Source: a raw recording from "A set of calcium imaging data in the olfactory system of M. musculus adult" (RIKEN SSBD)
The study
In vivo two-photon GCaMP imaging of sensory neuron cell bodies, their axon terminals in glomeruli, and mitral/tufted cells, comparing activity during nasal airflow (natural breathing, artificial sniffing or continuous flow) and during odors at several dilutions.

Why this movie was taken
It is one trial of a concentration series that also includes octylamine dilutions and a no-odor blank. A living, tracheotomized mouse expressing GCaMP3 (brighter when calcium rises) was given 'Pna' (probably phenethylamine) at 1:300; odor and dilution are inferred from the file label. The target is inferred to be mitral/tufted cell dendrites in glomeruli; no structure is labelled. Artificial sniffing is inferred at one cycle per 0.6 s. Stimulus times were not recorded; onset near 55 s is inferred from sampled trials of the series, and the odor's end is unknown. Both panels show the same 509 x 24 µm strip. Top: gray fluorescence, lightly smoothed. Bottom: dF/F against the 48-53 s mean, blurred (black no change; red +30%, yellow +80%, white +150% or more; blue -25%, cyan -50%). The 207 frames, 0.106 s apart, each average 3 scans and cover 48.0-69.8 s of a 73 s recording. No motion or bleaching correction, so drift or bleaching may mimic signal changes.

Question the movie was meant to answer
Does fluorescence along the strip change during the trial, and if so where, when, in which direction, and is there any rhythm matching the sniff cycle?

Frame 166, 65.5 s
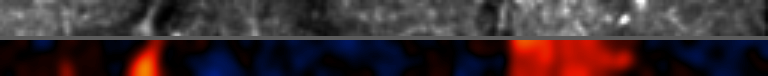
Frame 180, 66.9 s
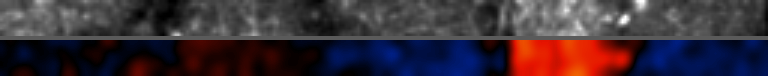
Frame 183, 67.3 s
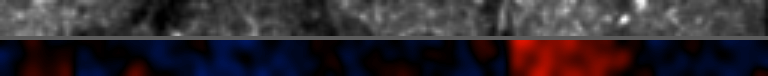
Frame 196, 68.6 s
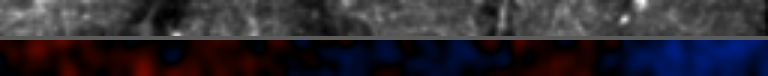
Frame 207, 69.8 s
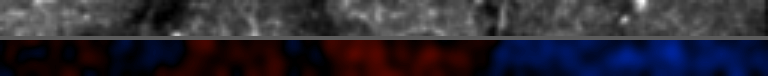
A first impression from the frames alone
Two neighbouring territories that shared sniff timing before the odor pulse nearly in opposition afterwards, to the end of the movie. Seen: before 55 s both territories brighten together (52.3, 54.8 s). Late on they alternate across the slender process: one high and the other low at 66.9 s, the reverse at 69.8 s. Traces in the notes put their peaks about 0.2 s apart, still so when the large calcium load has gone. Known: mitral/tufted cells can change sniff phase during odor. Inference: a phase shift that outlasts both the probable stimulus end (about 61.5 s) and the excitation looks like a short-lived memory in the glomerular circuit, or residual odor or receptor adaptation delaying input. Slow calcium clearance could delay a peak, but is less able to explain the shift once amplitudes are back to pre-odor size.

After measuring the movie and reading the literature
After odor, one glomerulus keeps opposite sniff timing
Two neighbouring patches of one mouse's smell centre that brighten together with each sniff before an odor brighten almost in opposition for several seconds after it, in two of four odor trials to the end of the movie and in the other two only briefly; the cause is untested.

Untested first: sniff pressure and odor in the nose were not recorded, sensory axons and a reference dye were not imaged, and the movie stops before recovery. The timing change is seen; its cause is not.

Mitral and tufted cells follow airflow through the nose even without odor, and each glomerulus has its own place in the sniff cycle. Before odor the territory past the slender process (E) peaks with its neighbour S, within 4-19 ms. Afterwards E peaks 192, 220, then 230 ms later in a 0.6 s cycle. In 145 control windows the difference never exceeded 70 ms. The shift fills E, ends at its borders, and survives changes of rows, detrending, frequency and gamma. Adding E's slow trend to the blank does not produce it, and planted delays are recovered. Frame averaging treats both territories alike. At 68.6-69.8 s E's mean is 4% above baseline with near-normal amplitude, yet the two signals correlate at -0.83.

The delay lasts to the end in 2 of 4 odor trials, this one and octylamine 1:900. At 1:8100 it is transient, at 1:2700 weak and brief, and the one blank lacks it. All come from one field in one animal.

Slow calcium clearance is a poor explanation: a single slow filter could add only tens of milliseconds, and E runs early under larger responses in the two weaker octylamine trials. At the very largest load, in 1:900, E's phase does slide, but toward earlier.

The memory reading is less secure. The delay does not start after the odor; it comes with E's slow excitation from about 58 s. In the two trials where that excitation ends in view, E becomes suppressed and the little rhythm left is near its old phase. I infer a late-arriving excitatory component that displaces the airflow rhythm and fades over seconds; here the apparently normal level at the end may be that fading excitation offset by suppression. Against this, the 1:8100 delay persists briefly at zero and even negative mean, though with little amplitude, and no recovery is seen in the two sustained trials. The component could be lingering amine, slow receptor-neuron firing or sniff-gated bulbar circuitry. Inhibition from S itself is unlikely, since the delay is present when S is almost silent.

The nearest paper opened describes mitral cells advancing their phase during odor (PMC7378796); another shows glutamate input returning slowly afterwards (PMC8059884). What is left is a delay after odor at near-normal amplitude. The probable source paper (Iwata and colleagues, 2017) is not open and may plot these traces, so I call it a new case of a known kind.

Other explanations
1. Calcium or GCaMP kinetics under load (0.05). Against: a single-pole filter adds at most 22-73 ms for tau 0.4-0.1 s; toy Hill simulations moved phase 7 ms or less; E leads S by 89-124 ms under larger loads in 2 of 2 weaker octylamine trials. For: in 1:900, at the largest load (dF/F about 2), E's phase slides by about 120 ms between windows (-89 to -207 ms) and its amplitude shrinks, so saturation may distort phase there, though toward earlier. Real GCaMP3 nonlinearity was not measured.
2. Motion, focus, bleaching, noise, processing (under 0.03). Against: sharp glomerular edges, tiny motion, normal blank, robustness and injection tests. No reference channel.
3. Circuit effect: sniff-locked inhibition carving a slow excitation (0.25, part of the above). For: near anti-phase with S. Against S as its source: the lag is present while S's rhythm is 0.009 (Pna, 58.5-61.5 s) or 0.022 (1:900, 62.5-65 s). Other sources untested.
4. Residual odor acting as a weak ordinary odor (0.15, part of lingering input). Against: the lowest octylamine dose gave an early phase (-98 to -124 ms), and D returns to or below baseline while E persists. For: desorption need not mimic a delivered dilute odor.
5. Timing memory with the circuit truly back at rest (0.1). For: 1:8100 at mean 0.00. Against: E still falling in the 2 sustained trials; near-normal phase within about 3 s of the 1:8100 rebound.
The remaining few per cent is unassigned.

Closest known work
Nearest opened: PMC7378796 (passages read): mouse sensory neurons and mitral/tufted cells are sniff-locked, and mitral cells phase-advance during odor excitation. Same: odor changes sniff phase. Differs: an advance during odor, not a delay after it. Left as new, within what I could read: a delay of about 0.2 s lasting several seconds after odor, ending at near-normal mean and amplitude.
PMC8059884 (passages read): glutamate input to mitral/tufted dendrites has odor- and glomerulus-specific latencies, slow facilitating rises and increases that return slowly after odor offset. Same: slow late input. Differs: no post-odor phase reversal in the passages read.
PMC3761593 (Patterson 2013, odor afterimage; not available; title from citations): persistence after odor by title; phase could not be checked.
Matsumoto 2009, odor-induced persistent discharge of mitral cells (citation only, no PMC id, not opened).
PMC5719977 (passages read): mitral cell adaptation to background odor; no post-odor phase result in those passages.
PMC3610170 (passages read): M/T calcium follows sniffs, including apparent offset responses from sniff bursts; here the sniff period stays 0.6 s.
PMC3432043 (opened; none of the four post-odor or phase-shift phrases matched).
Iwata 2017 Neuron (probable source; not open).

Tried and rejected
Rejected: motion and edge effects; S's recovery as the source, by using L; noise, 145 null windows; slow kinetics, filter bound and toy simulation; raised activity alone, since in the blank E rises at 56-58 s with its lag at 12 ms; changed sniff rate.
Processing: each frame averages 3 scans (0.106 s) and the top panel is spatially smoothed. Both apply equally to E and S and cannot create a relative delay. The strip is a single plane, not a projection. A falling trend in E could bias a fit, but adding that trend to the blank gave no shift. The excerpt does matter: it ends at 69.8 s, before recovery could be seen.
Measurements against my reading: late phase at zero or negative mean in 1:8100, and no clean return in 1:2700 or 1:8100 because the rhythm is almost gone; phase slide of E at the highest load in 1:900. References also move: in this movie L goes from 0.37 to 0.28 s during odor and back to 0.33, and D drifts from 0.17 to 0.10 s, so the order of the other territories is not perfectly fixed, though the changes are much smaller than E's. The planted 230 ms delay read 20-30 ms short because 30% of the old rhythm remained in it. The blank is not wholly inert: S dips and E rises at about 55-61 s, perhaps valve airflow or contamination.

